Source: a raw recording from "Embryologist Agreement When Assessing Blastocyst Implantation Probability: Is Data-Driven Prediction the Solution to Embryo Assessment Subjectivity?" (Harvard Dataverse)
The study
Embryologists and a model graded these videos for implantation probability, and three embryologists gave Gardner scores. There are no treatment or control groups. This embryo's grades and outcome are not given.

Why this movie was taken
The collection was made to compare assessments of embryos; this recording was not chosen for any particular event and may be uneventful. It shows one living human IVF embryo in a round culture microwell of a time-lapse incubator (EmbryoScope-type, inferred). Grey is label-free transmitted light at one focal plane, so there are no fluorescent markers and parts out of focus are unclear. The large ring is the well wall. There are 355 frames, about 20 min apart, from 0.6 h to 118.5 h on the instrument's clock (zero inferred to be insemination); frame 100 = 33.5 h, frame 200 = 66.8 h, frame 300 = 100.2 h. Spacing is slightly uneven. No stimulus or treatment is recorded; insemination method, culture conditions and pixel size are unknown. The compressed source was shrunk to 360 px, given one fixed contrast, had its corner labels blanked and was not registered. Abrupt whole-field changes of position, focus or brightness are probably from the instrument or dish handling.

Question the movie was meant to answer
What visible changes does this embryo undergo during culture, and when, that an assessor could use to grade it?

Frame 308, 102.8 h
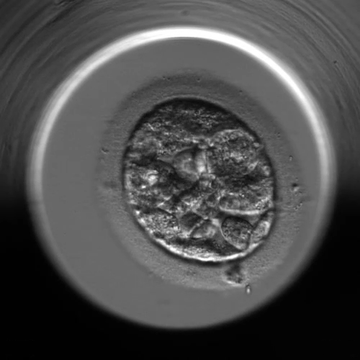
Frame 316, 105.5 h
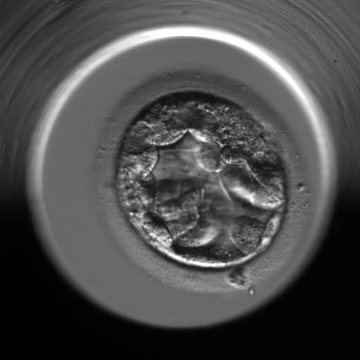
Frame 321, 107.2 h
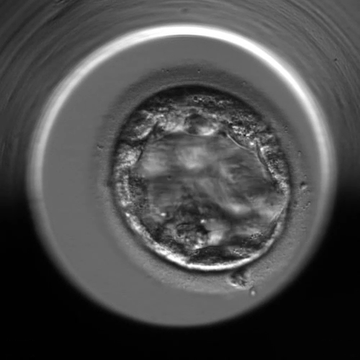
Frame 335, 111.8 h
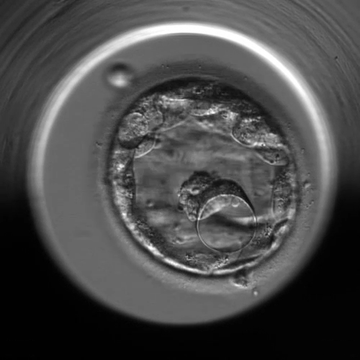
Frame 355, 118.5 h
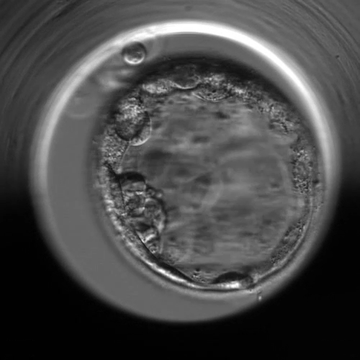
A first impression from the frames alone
A thin-walled clear vesicle inflates inside the blastocoel, capped by a granular crescent, then separates from the lump. Frames: a paler rounded part appears beside the granular lump at about 110.5 h. By 111.8 h it is a sharp, thin-walled sphere nearly a third of the embryo's width with granular material pushed to one side, and by about 112.5 h it has parted from the lump. Known: trophectoderm pumps fluid inward, and damaged cells can swell. Inference: it could be a small group of enclosed cells or fragments that kept apicobasal polarity and built its own cavity (a miniature blastocyst-like vesicle), a cell with a giant vacuole, or terminal osmotic swelling. Fast growth and a sharp, smooth wall inside an already expanding cavity are not ordinary inner cell mass behaviour.

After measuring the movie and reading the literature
Clear bubble beside cell clump inside blastocyst
In one of four human embryo movies, a clear, thin-walled bubble lying against a clump of loose cells inside the five-day-old embryo came into sharp view and then lay apart from the clump, but its swelling was not shown and its origin is unknown.

The swelling that made this event interesting could not be shown, and the tests of its cause (focal stacks, membrane, DNA, polarity and death markers) cannot be run on a single-plane, unstained movie. What remains is one event in one of four embryos.

This embryo fragmented heavily from its first division (movie sheets) and later carried a granular lump in its cavity. Beside it, at 111.8 h, a smooth, thin-walled ring can be traced through nearly a full circle, with a radius of 28.9 px, its diameter a little over two fifths of the egg's. A crescent lies over it. Twenty minutes later a blurred sphere lies below the lump without a visible crescent, and the lump then moves away. Blurred spheres seen until about 117 h are probably the same object, but the track is broken.

Partial arcs from 110.2 h already fit 26 to 29 px. The best estimate of volume gain is about 20%, with an error that includes none or nearly a doubling. What plainly changes is sharpness, so focus alone could have produced the apparent inflation, though not the sphere. Earlier, the place looks granular: the sphere either formed within about two hours or was hidden. Later apparent radii of 33 and 41 px run against a constant size, but those frames are defocused.

The crescent vanishes as a smooth round body appears on the lump. Their volumes agree only loosely, and the two flanks of the crescent give conflicting estimates, so I keep this as a suggestion. I favour a large bleb or vacuole that came away from a cell of the lump. A living cell with a giant vacuole, or an older vacuole merely uncovered, are serious rivals. A miniature blastocyst is unlikely because no cell outlines are seen in the wall.

None of three other embryos repeats the event. They show a cell-like sphere in one cavity, a clear sphere outside another embryo and loose round cells in a third.

Vacuoles and the exclusion of vacuole-bearing cells in human embryos are in print (PMC9627164), and single-celled mouse embryos can fill vacuoles as large as a blastocoel (PMC8096435). What is left as new is one descriptive example of such a sphere lying free of the lump inside a human blastocyst. The source article was not available; its data record does not mention it.

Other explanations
1. Live cell with a giant pumped vacuole (signet-ring form); about 22%. For: crescent of cytoplasm at 335; single-celled mouse embryos inflate large vacuoles (PMC8096435). Against: no crescent seen at 336 (rotation or defocus not excluded); no growth resolved over 330-335. The larger apparent radius at 349-351 would favour it if real.
2. Pre-existing vacuole, swollen cell or wall cell merely entering focus or uncovered by movement; about 20% as a full account. For: near-final radius in every frame where an arc can be fitted; much of the change is focus. Against: opaque granular material at the site until about 327, though that could be overlying. A wall cell is disfavoured because the interior is see-through and the sphere is against the lump.
3. Miniature blastocyst-like vesicle of several polarised cells; about 7%. For: round, fluid-filled, cells on one side. Against: no cell outlines in the wall, no resolved growth, cap not seen afterwards.
4. Imaging or processing artefact as the source of the sphere; under 1%. The 1.4-fold shrinking, compression and fixed contrast cannot make a sharp near-complete ring with a crescent, and sphere and lump recur at other positions. Single-plane focus, however, could produce the apparent inflation (rival 2).

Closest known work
Nearest opened: PMC9627164 (passages read), vacuoles in human embryos on days 3-4 by time-lapse; it says vacuoles arise from oocyte to blastocyst stages, citing Ebner 2005 (not opened), and that vacuole-bearing cells can be left out of compaction. Same: clear round membrane-bound inclusions, excluded cells. Differs: days 3-4; the passages read do not describe a vesicle apart from its cell in the blastocoel.
PMC8096435 (passages read): mouse Myh9/Myh10 mutant or fused single-celled embryos accumulate fluid in vacuoles reaching blastocoel size. Same: one cell can make a large fluid vesicle. Differs: mouse, whole embryo, no release into a cavity in the passages read.
PMC10310642 (keyword look-up only, no match for blastocoel/vacuole/cavity; abstract): debris expelled from human blastocysts. Differs: debris left in the zona.
PMC13059644 (passages read): blastocyst fragmentation scored by time-lapse; no vesicle in those passages.
Abstracts only: PMC7539487, PMC8085119.
Left as new: one human example, at day 5, of a vacuole- or bleb-like sphere lying apart from a lump within the blastocoel; descriptive only.

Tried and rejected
Automatic circle fitting: worked at 335, failed at 334, and locked onto wrong edges in ITWO_840, so hand-picked points were used. Granularity over time: gradual and confounded by lump movement. Top-to-bottom shading: -15.2 at 335 but 40.1 at 336, and of both signs in reference discs elsewhere in frame 336, so unusable. Growth from 340, 349, 351: defocused; 340 spans r 23.0-65.3 px. Crescent-to-round-body volume match: flanks disagree, kept only as a suggestion. Tracing back to the bright lens at 312-321: identity not established.

